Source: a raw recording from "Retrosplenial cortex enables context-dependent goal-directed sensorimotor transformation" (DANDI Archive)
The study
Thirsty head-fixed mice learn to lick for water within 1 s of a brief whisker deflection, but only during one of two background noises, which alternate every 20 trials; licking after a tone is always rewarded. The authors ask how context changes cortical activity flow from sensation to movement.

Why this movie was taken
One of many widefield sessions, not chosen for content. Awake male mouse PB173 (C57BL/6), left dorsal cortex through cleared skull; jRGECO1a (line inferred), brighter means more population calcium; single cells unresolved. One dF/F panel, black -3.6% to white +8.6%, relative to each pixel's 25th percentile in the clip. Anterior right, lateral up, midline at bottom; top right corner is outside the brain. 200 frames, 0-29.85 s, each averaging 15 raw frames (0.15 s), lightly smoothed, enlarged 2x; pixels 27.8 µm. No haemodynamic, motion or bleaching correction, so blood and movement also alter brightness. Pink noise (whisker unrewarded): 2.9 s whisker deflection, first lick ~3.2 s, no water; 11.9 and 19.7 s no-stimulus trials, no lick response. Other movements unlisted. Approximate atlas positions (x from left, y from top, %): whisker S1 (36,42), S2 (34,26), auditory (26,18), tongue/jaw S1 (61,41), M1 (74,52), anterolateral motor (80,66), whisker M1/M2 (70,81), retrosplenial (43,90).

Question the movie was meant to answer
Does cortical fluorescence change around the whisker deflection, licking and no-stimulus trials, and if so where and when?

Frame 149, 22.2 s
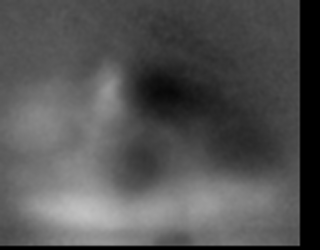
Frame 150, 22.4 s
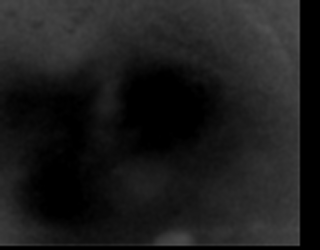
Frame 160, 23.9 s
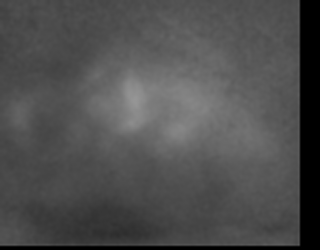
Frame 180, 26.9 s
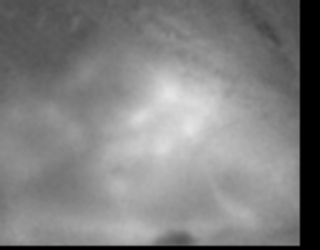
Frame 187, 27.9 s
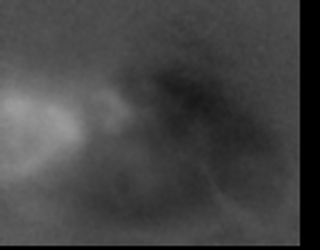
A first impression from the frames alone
The same two-network split appears 6.75 s apart, each time between two near-global silences. Seen: at 22.2 s (frame 149) and 28.9 s (frame 194), almost the same map appears. A medial band from retrosplenial to whisker motor cortex and the visual block are raised. Face cortex through M1 is at or near the floor, with a steep border between the groups. Each split follows a low (22.1, 28.8 s) and precedes a deeper one (22.4, 29.4 s). Notes report a partial version at 7.8 s. The frontal vessel is not bright, unlike the movement bouts. Known: cortical areas form medial and lateral somatomotor networks, and synchronised states can alternate in quiet wakefulness. Inference: this may be a stereotyped sequence in which the medial/visual network recovers early while face cortex skips a cycle, rather than random local down states. With two strong cases, chance is not excluded.

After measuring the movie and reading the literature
Face cortex dips while midline cortex is spared
In one 30-second recording of an awake mouse, the face area of the cortex dimmed nine times while the midline did not; the same kind of map appears in four other recordings, but whether it comes in a fixed order between two broad dips could not be decided.

The tests that would settle the proposed sequence could not be run: whole sessions at 100 Hz, haemodynamic correction, and behaviour video. What can be counted is the map.

Cortex here does not dim as one sheet. In 17 of 200 frames, forming 9 events, face cortex is low while the midline band is not. The reader's two frames, 149 and 194, are the strongest and correlate at 0.82. Broad lows covering 86-96% of analysed pixels border both. The map appears in 4 of 4 other calcium movies, 1 to 5 events each, and in 0 of 1 tdTomato control. Control steps are 3.6-5.4 times smaller. A calcium origin is inferred, not shown: one control, no blood correction.

Some details count against the description. Only frame 149 has medial and visual cortex truly raised; at 194 they sit at median and the barrel field has opposite sign. Several matching frames do not lie between broad lows.

Both frames are extremes of one axis, lateral orofacial against medial and visual cortex. Leaving both episodes out, the second principal component still matches them at 0.80 and 0.91. A related component occurs in the other movies (0.49-0.81), but partly in the control (0.48). In this clip face cortex varies more slowly than medial cortex; that is not general.

The order is undecided. Against surrogates keeping spectra and lags, the number of splits between lows gives p = 0.03-0.30 over nine threshold pairs; the share of splits gives 0.01-0.09. Both include the events that suggested the idea. With a seed epoch left out, shift tests run from under 0.01 to 0.25. No other movie exceeds chance, 0 of 4. Medial cortex rose more after 4 of 4 lows bordering the splits, but after only 8 of 14 overall, with no lagged lead. 'Skips a cycle' is thus unproven.

Processing matters. Averaging 0.15 s hides onset order and anything faster than 3.3 Hz. The 25th-percentile zero inflates 'raised', and the display floor clips the deepest lows. A 30 s excerpt yields two strong cases. None of these would draw area-shaped opposed maps.

The source paper's passages give averaged seed correlations, not moments. The nearest paper opened, PMC10592480, reports resting fluctuations of anterior lateral cortex decoupled from posterior cortex in the same indicator line. PMC12894671 reports visual-retrosplenial 5-Hz bouts. What is left as new is small: the instantaneous map in this setting, and an order that longer data must test.

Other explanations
1. Fixed sequence in which medial/visual cortex recovers early and face skips a cycle. FOR: medial rose more than face after 4 of 4 lows bordering the splits and after frame 56; the sandwiched share p = 0.01-0.09. AGAINST: over all lows medial rose more in 8 of 14 here and 5/8, 7/10, 9/14, 7/11 elsewhere; control 3 of 7 was not counted separately by raw rise (z-rise 2, raw 3); no medial lead in lagged correlation here (0.03 versus -0.08, peak at zero); sequence above chance in 0 of 4 other movies. About 15%.
2. Bout of 3-5 Hz visual-retrosplenial oscillation, undersampled at 6.7 Hz. FOR: V1 alternates frame by frame in 147-156; such bouts are published. AGAINST: longest alternating run (12) is ordinary for V1's spectrum (p = 0.31). Frequency untestable with 0.15 s averages. About 15% as a contributor to the main explanation.
3. Blood, motion or lamp artefact. FOR: partly similar PC2 in the control (0.48); off-brain corner follows global mean. AGAINST: control steps 3.6-5.4 times smaller, no control frame at r > 0.6, area-shaped borders. One control, another mouse, no haemodynamic correction. About 8%.
4. Awake hippocampal ripples: not testable; published deactivation is strongest in retrosplenial cortex, which the splits spare. Under 5%.

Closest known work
PMC10592480 (opened, passages), nearest: awake Thy1-jRGECO1a widefield with haemodynamic data. Same: at rest, large random-phase fluctuations in anterior lateral frontal cortex (about 0.1-6 Hz) decouple it from posterior regions. Differs: windowed correlations; in the passages read, no single-frame maps or paired lows. Left as new: only the instantaneous map in this task setting and the undecided order between lows.
PMC12894671 (opened, passages): voltage imaging, awake mice; spontaneous 5-Hz bouts in V1 and similar oscillations in retrosplenial cortex. Differs: indicator, frequency, no face opposition.
PMC9876570 (opened, passages): cortex-wide deactivation around awake ripples, strongest in agranular retrosplenial cortex. Differs: hippocampal trigger, opposite regional emphasis.
PMC13313688 (source, opened, passages): averaged seed-correlation networks.
PMC5328594 (abstract only): spontaneous cortical motifs, awake and anaesthetised.
PMC10015011 (abstract only): local wave events and complexity increase with wakefulness.

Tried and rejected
Frame duplicates and off-brain flash: none found. V1 oscillation from the alternating run: not beyond surrogate. Medial lead by lagged correlation or across all lows: not general. Shifting face against medial: uninformative, since the areas are positively coupled (4 split frames versus 20 under shift). Slower face cortex as a general rule: fails in other mice. PC2 match being circular: rejected by leave-out PCA. A flat 'order is chance' verdict: withdrawn after the threshold sweep. Searches for two opposed delta patterns and cortical motifs gave nothing closer.

